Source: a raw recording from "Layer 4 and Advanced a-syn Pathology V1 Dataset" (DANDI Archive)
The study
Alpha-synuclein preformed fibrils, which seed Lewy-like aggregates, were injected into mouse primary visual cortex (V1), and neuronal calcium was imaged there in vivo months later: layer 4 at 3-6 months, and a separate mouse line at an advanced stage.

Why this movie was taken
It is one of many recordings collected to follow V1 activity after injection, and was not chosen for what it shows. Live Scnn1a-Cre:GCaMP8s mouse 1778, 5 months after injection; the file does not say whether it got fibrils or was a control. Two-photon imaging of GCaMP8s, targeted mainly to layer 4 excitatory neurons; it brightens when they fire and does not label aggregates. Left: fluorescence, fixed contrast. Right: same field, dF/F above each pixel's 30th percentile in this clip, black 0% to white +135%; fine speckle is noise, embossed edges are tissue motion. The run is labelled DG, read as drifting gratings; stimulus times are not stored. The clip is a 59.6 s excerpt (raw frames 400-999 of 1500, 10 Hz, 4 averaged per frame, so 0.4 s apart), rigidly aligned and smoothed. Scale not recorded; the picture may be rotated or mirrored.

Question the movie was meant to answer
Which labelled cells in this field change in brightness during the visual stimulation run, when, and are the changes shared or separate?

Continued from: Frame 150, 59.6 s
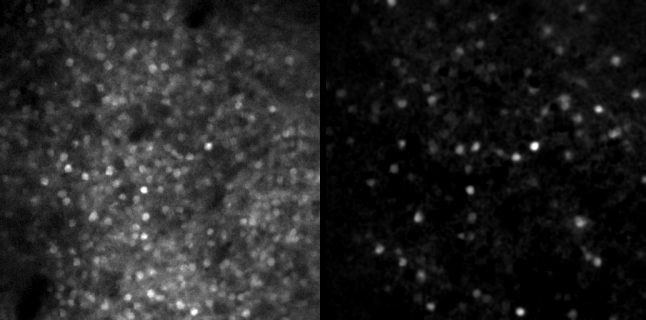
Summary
Layer 4 of visual cortex receives thalamic input, and its neurons excite one another under local inhibition. GCaMP8s reports the calcium that enters when they spike. Over this minute a sparse, changing set of somata carried the activity, and weaker neuropil rises came and went beneath it. Early on, one flank neuron returned in bouts about four seconds apart (reaching the top of the range near 2.4, 6.8, 10.4 and 13.6 s), while other cells took turns. About a dozen neurons brightened together at 14.0 s, central and lower-flank cells followed at 15.6-16.0 s, and many somata outlasted the neuropil signal. Activity then passed to lower-field neurons (21.6-22.8 s), a side-edge neuron (24.0 s), other flank and central groups (27.6-33.2 s) and a lower-central ensemble (40.8-41.2 s). A central neuron switched on at 43.2 s and stayed strongly raised to the end. The broadest recruitment, in the upper and middle field, began abruptly at 54.4 s and involved about 45 neurons by 56.0 s. By 59.6 s a neuron right of centre led. Differing inputs or tuning, with local excitation, probably produce this turnover. Tissue movement inflated some broad rises.

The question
The movie answers this partly. More than a hundred labelled neurons change, and the strong changes are mostly separate: the leading cells at 0.0, 12.8, 24.0, 40.8 and 59.6 s differ considerably, with some repeats. Small groups rise together, as at 14.0, 22.4, 41.2 and 54.4 s, but their members fade at different times. At 24.0 s many somata are active above silent neuropil, so their signals are not simply spillover. A weaker shared component exists, probably including real activity near 6.0, 12.4, 25.2-26.0 and 41.2 s; at 23.6 s its cause is open, and motion contributes at 47.6 s. Three other grating runs of this dataset, one from this mouse, show a clear 4.0 s cycle in neuropil and somata, and two spontaneous runs show none. Here the neuropil lacks it and the somata carry it only weakly, led by about a tenth of cells. Gratings therefore probably pace some cells but do not explain most of the turnover. Without stimulus times, no single change can be assigned to one.

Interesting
First, nearby neurons can change in opposite directions, as in the pair right of centre at 57.6-59.6 s. Tuning in mouse visual cortex is intermixed with only weak clustering (PMC4974656), which could produce this, as could local competition. I am fairly sure of the separation but not its cause. Repeated gratings with known times, and source demixing with neuropil subtraction, would test it.

Second, the central neuron stayed at least about 80% above baseline for over sixteen seconds (43.2-59.6 s), through population lulls and with repeated rises. It probably fires persistently or is unusually excitable; slow calcium clearance alone would not produce the repeated rises. Targeted electrical recording with imaging would test this, and comparing fibril-injected with control mice would test a link to pathology.

Third, some neuropil rises accompany signs of tissue movement (47.6, 52.8 s), yet across the clip the rises do not blur the quiet somata, so defocus is not their general cause. Elsewhere, mouse visual cortex neuropil follows gratings and also fluctuates coherently without them (PMC5519560). Running or arousal might drive both signal and movement. My confidence in that link is low. Running and pupil records, a calcium-independent reference fluorophore and volumetric imaging would help.

